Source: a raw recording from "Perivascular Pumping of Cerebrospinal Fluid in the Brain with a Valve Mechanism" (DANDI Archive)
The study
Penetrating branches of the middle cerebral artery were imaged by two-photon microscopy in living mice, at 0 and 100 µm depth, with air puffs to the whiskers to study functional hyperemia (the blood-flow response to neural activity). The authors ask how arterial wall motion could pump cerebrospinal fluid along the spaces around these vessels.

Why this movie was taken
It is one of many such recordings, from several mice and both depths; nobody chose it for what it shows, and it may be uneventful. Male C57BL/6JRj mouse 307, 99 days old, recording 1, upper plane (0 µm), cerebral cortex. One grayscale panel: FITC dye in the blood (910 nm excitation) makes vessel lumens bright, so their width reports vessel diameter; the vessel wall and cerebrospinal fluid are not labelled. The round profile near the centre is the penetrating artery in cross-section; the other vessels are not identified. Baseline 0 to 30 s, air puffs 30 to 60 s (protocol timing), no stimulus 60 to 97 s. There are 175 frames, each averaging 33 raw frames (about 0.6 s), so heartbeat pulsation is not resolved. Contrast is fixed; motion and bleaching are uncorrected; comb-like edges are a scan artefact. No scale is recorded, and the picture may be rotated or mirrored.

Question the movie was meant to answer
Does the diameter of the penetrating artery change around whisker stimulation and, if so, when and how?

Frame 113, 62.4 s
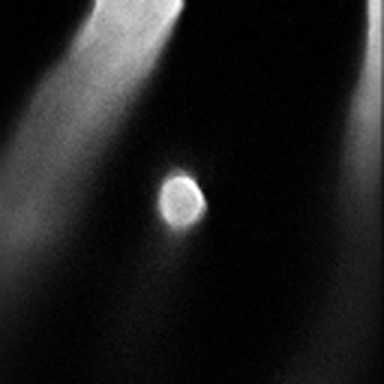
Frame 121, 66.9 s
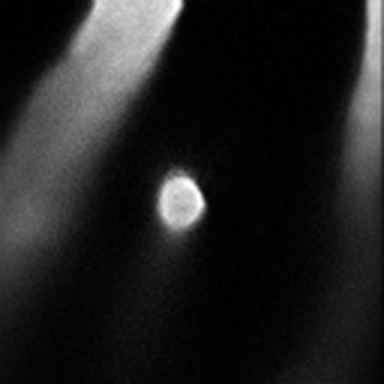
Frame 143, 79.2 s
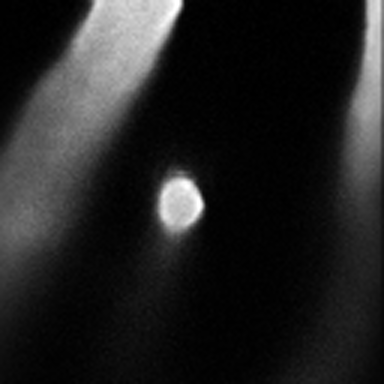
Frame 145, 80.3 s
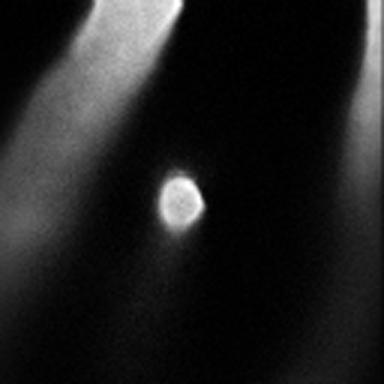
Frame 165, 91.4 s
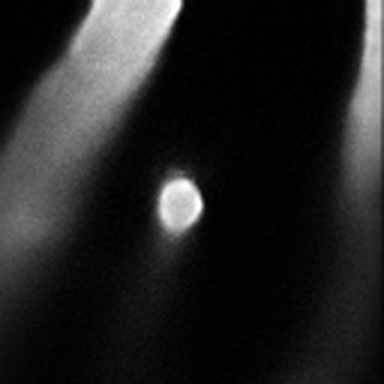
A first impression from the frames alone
The artery narrows slowly from late in the puffs and does not recover by the end. Seen: from about 54 s, before the scheduled puff offset, the lumen shrinks. By about 84 s it is some 4% below early baseline in mean diameter (values from the notes), and it then stays there. Neighbouring vessels near 84 s look as bright as in baseline, so a simple depth change does not readily explain it. Known: arterioles can undershoot after dilating, but here almost no dilation comes first. Inference: a slow rise in muscle tone, from arousal, low carbon dioxide, pressure change or surround constriction, is possible; tilt of a bent segment is the main rival.

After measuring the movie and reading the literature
Brain artery slowly narrows four percent, cause unknown
In one recording a small brain artery's outline became about 4% narrower over a minute and a half; shifts of the whole focal plane do not explain it, but local tilting of the artery could, and nothing shows that the whisker puffs caused it, because the same mouse had an equally large narrowing before any puff in another recording.

What could not be tested comes first: there is no recording of this vessel without puffs, no z-stack, no wall label and no physiology log. The cause of the narrowing is therefore untested.

The narrowing itself is seen. Along 72 radii the artery falls from 51.75 to 49.49 enlarged pixels (4.4%) at 0.21 pixel noise, and stays low to the end. Fixed thresholds give 2.8-3.5%. The large neighbour does not narrow, and synthetic shrinkage is recovered. This is one artery in one recording.

The timing is mixed. A small decline is already present in baseline, about a quarter of the total, but the steep part does start near 54 s, after a small bump. The first reader's onset is the start of the steep phase.

Neighbours are not as bright as in baseline throughout: most brighten by 18-26% in late spells, so the focus moved. Whole-field focus nevertheless fails as the explanation: frames matched for position and neighbour brightness differ by 3.5% (26 of 31 late frames), and frames matched for the artery's own edge sharpness by 2.1 pixels (17 of 31). Local tilt is harder to dismiss. The artery slides about 2 pixels beyond the shared motion, in step with narrowing (r=-0.93); the narrowing is one-sided; the right wall sharpens. One plane cannot separate tilt from one-sided constriction.

Across movies the picture is weak. Late diameter is below 15-30 s in 1 of 5 others, and below 0-15 s in 2 of 5; this movie's fall is the largest of six. In the same mouse, deeper, the artery fell 5.4% before any puff, showing that such falls can occur without puffs, though only 1 of 6 baselines did so and some motion accompanied it. All five others dilate in the puff window, by 3.7 to 22.7%; this artery by 0.9%.

Processing is an unlikely cause: averaging 33 frames could blur motion, but blur enlarged the measured diameter in the synthetic test; bicubic enlargement adds no trend; contrast is fixed; only 25 raw frames are left out. A single optical section, however, leaves tilt open.

The nearest paper opened describes spontaneous, state-dependent arteriole diameter changes in sleeping mice; nothing here is established as new beyond another instance. The record does not mention the narrowing and the source paper could not be opened.

My judgement: spontaneous calibre drift about 45%, local tilt 25%, stimulus-linked constriction 18%, whole-field focus 10%, threshold or bleaching 2%. A post-stimulus average here could be mistaken for an undershoot.

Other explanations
(1) Local tilt or sliding of a bent, tapered segment through the plane: about 25%, NOT excluded. For: after removing the shared motion component the centroid still moves about 2 px, tracking diameter at r=-0.93; anisotropic narrowing; right edge sharpens steadily (4.40 to 3.29 px, r=0.57 with diameter). Against: edge-matched frames still differ (17 of 31); fast edge-sharpness changes do not predict narrowing (predicted +0.03 to +0.15 px); one-sided wall retraction alone would move the centroid by up to about 1.1 px (inference). (2) Stimulus-linked constriction, undershoot or surround constriction: about 18%. For: steepest fall starts late in the puffs; about three quarters of it comes after them; largest of 6; rec_16006576 also ends 2.1-2.8% low. Against: decline starts in baseline; same-mouse pre-puff fall; 4 of 5 others are not below their 15-30 s level; here puffs gave almost no dilation (+0.9%). (3) Whole-field focal drift: about 10%. For: three of four neighbour regions brighten 18-26% in late spells, beyond the 0-9% predicted by lateral shift. Against: spells come and go while diameter keeps falling; fast excursions slightly widen it (+0.12 +/- 0.03 px, 39 frames); matching leaves 3.5%. (4) Bleaching or threshold: about 2%; lumen brightens, and fixed thresholds still give 2.8-3.5%.

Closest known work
Nearest opened: PMC9941497 (passages): spontaneous, state-dependent arteriole diameter changes in sleeping mice, with slow oscillations in NREM sleep and constriction at arousal. Same: penetrating arterioles, two-photon, slow changes without a stimulus. Differs: sleep state was recorded there and is unknown here. What is left as new: nothing established beyond one more instance. PMC10371106 (passages): air-puff hyperemia in awake mice and discussion of noradrenergic surround constriction; 5-s puffs, no slow non-recovering narrowing in the passages read. PMC7758506 (passages): whisker hyperemia; no undershoot result in the passages returned. PMC12017770 (abstract opening only): pyramidal-cell firing can constrict arterioles. PMC12567072 and PMC10336390 (opened, passages): endfoot-valve models, no matching diameter trace found.

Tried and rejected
Fixed versus relative thresholds: narrowing stays but is smaller. Neighbour width as negative control: no narrowing. Fast focus excursions predict +0.07 to +0.16 px from neighbours, wrong sign. The same fit to a fixed halo ROI predicts -0.31 px, right sign, about 14% of the effect, and its raw correlation with diameter is 0.87; discounted because the moving artery leaves that ROI and in the artery frame the halo does not fade (0.058 to 0.063), although the left-side glow does (0.036 to 0.028). Phase correlation failed on a library argument; a least-squares shift was used and is approximate along the oblique left vessel. 70% threshold unusable in rec_16006593. My first draft counted rec_16006564 as a repeat; that holds only against 0-15 s and is now stated.

